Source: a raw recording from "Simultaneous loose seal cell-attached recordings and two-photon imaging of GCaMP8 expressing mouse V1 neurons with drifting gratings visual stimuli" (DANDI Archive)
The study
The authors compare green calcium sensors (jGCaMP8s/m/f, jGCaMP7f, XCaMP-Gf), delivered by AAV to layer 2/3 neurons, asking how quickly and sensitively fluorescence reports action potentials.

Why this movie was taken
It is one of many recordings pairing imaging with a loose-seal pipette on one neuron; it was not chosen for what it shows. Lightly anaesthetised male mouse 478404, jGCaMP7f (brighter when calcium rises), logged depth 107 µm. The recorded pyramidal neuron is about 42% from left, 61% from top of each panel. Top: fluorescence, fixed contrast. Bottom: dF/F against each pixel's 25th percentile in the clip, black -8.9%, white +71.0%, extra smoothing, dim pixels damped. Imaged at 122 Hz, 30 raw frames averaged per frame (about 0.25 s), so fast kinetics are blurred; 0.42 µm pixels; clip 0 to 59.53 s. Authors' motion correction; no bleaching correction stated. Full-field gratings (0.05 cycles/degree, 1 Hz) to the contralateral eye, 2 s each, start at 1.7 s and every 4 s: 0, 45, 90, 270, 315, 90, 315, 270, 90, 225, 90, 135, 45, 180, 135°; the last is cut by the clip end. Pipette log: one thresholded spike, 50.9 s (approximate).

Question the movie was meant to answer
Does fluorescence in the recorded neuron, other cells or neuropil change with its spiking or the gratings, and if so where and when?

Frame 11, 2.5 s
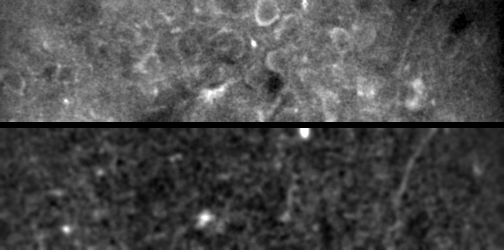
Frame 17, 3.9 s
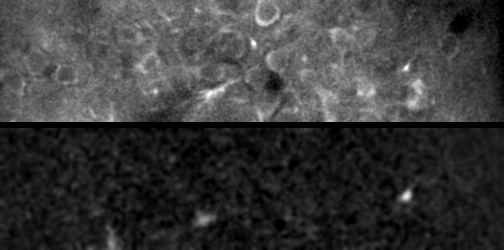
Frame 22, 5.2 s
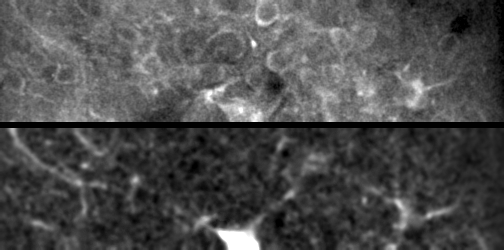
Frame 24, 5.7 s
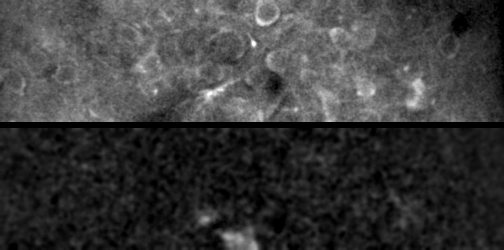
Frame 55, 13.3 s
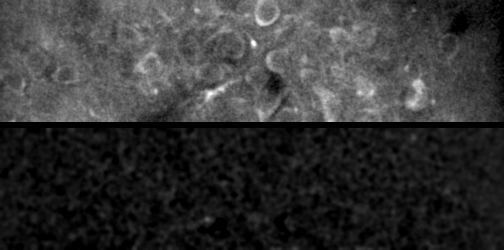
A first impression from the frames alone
A hot spot inside a large cell's outline answers almost every grating orientation. Seen: a compact spot at an unchanged place is visible at 2.5 s (0°), 6.6 s (45°), 15.3 and 30.5 s (270°), 18.7 and 27.1 s (315°), 39.1 s (225°), 43.8 to 44.0 s (just after 90°), 46.0 to 47.2 s (135°), 54.1 to 54.4 s (180°) and 58.1 to 59.0 s (135°), some of them faintly. It is absent in quiet frames such as 13.3, 17.0, 25.3, 45.8 and 56.3 s. The notes recognised only the late events. Inference: a broadly driven process, perhaps a vertical dendrite or interneuron process seen end-on over the cell, or less likely a compartment of the cell itself such as a nuclear infolding. Its broad responses contrast with nearby spots that look selective.

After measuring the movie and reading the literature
A calcium hot spot answering every grating direction
In one recording, a tiny structure about 3 by 1.4 µm, seen within a nerve cell's outline beside its nucleus, brightened in all 15 showings of moving stripes; it probably belongs to a different nerve cell's fibre rather than to the cell around it, but no fibre could be traced.

What decides this finding, a look above and below the cell, cannot be done: there is no z-stack, no traced process and no cell-type label. The response is seen; whose structure it is remains inferred.

In mouse visual cortex much of the calcium signal around cell bodies comes from axons and dendrites. The first reader noticed one compact spot inside a large cell's outline that answered nearly every grating, and guessed at a foreign process.

The spot is there, about 2.7 by 1.4 µm. It rises in 15 of 15 presentations, by 23% on average, and none of 121 off-phase shifts of the trace matches that. With a strict noise estimate 9 of 15 single trials pass and 90° does not; with a photon-like estimate 14 of 15 pass. Raw brightness changes by 34 units, against 12 for the rim and 7 for neuropil, so dF/F scaling is not the cause. Averaging may merge boutons but would not create it.

The description needs trimming. The spot abuts the nucleus rather than filling its middle. It is weakly tuned, much like neuropil. Neighbours are on average more selective, but 9 of 51 are broad too.

It is not only neuropil: a generous model leaves 19% of its variance, about two-thirds above estimated noise. That remainder follows two spots 48 and 61 µm away, chosen in one half of the movie and confirmed in the other, more than it follows the enclosing cell's rim. The rim comparison is weak, because its own remainder is mostly noise and one sector gives a corrected correlation of 0.62. A nearby bright blob also brightens slightly, and removing focus proxies cuts the spot's response to 14%, still positive in 13 of 15. Axial movement was not measured directly.

I favour a neurite or bouton cluster of another broadly driven neuron, at about 70%. A compartment of the cell itself remains possible. Whether the two distant partners share its axon or merely its visual drive is unresolved, and the correlated spots were not significantly nearer to cell edges.

Broad spots are common: 65 of 333 maxima here, and some in 5 of 5 other movies. I could not establish another within a cell outline; that test was unspecific.

The source paper treats neuropil as contamination, and I found no mention of such spots. Signals in inhibitory boutons around cell bodies and reliable neuropil grating responses are published. What remains is one clear, unlabelled example, and a practical caution: a region drawn over this cell could inherit a response that probably belongs to something else.

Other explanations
Compartment of the enclosing cell (infolding, cytoplasm): 15%. For: inside the outline; raw r with rim 0.83; the weak rim test above cannot exclude it. Against: low partial r, rim amplitude one third.
Pure neuropil or dF/F amplification: 10%. For: r 0.85 by frame, 0.86 by trial. Against: raw change 4.6 times neuropil; a rich model leaves 19% of variance, about two-thirds above the noise estimate.
Motion, focus, light leak, saturation: 5%. Lateral shift SD is 0.03 px and not stimulus-locked; vessel and dark areas change 0.3 to 2.3 raw units; no saturation. Against me: a nearby bright blob also responds (2.2%, t 4.3) and correlates 0.60 with the spot, though 0.02 after neuropil removal; regressing out three focus proxies cuts the response to 0.137, 13 of 15 positive, t 5.6. These proxies carry real signal too. Axial motion itself was not measured.
Competing with 'one shared axon', not with 'foreign process': separate processes sharing a visual drive, about 60% as the reason for distant partners. Residual correlation is general (mean 0.13 among broad pairs; held-out 0.16 to 0.84 in four other movies).
Processing: averaging 30 frames and 0.7 px smoothing blur time and could merge several boutons into one spot; they cannot create a stimulus-locked local maximum. One focal plane projects about an optical section, so a process above or below would appear inside the outline. The lower panel's percentile scaling is not the cause, because the raw panel shows it. The clip is 60 of about 160 s of raw frames; the rest was not seen.

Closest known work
PMC13096637 (opened in passages), nearest: in vivo two-photon GCaMP6s imaging of GABAergic boutons in mouse V1, population coupling, putative baskets around excitatory somata. Same: bouton-scale signals at cell bodies coupled to the population. Differs: labelled inhibitory axons, Alzheimer model; no grating tuning in the passages read.
PMC5519560 (opened in passages): V1 neuropil patches respond to gratings more reliably than somata, correlated over at least 200 µm, more so under light anaesthesia. Differs: patches, not single structures.
PMC10060165 (opened in passages): source paper; interneurons express the sensor and tune less sharply.
PMC5792425 (opened in passages): bouton structure in V1 L2/3; activity from cells, not boutons.
PMC1950097 and PMC3403568 (abstracts only): nuclear calcium and infolded nuclei.
Kerlin 2010 (PMC3327881) was not available.
Left as new: only one more unlabelled example, at a cell's nucleus, in jGCaMP7f data.

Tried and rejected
Rejected: lateral motion, leak, saturation; low-baseline amplification; mid-nucleus position; breadth as unusual, 65 of 333.
Inconclusive or against me: rim test, too noisy; single-axon test, depends on noise; soma-edge enrichment, not significant; search for other in-outline spots, ring test unspecific; 90° response under strict noise. The circle fit uses only the right-hand rim. Frames of 0.25 s prevent a latency test.

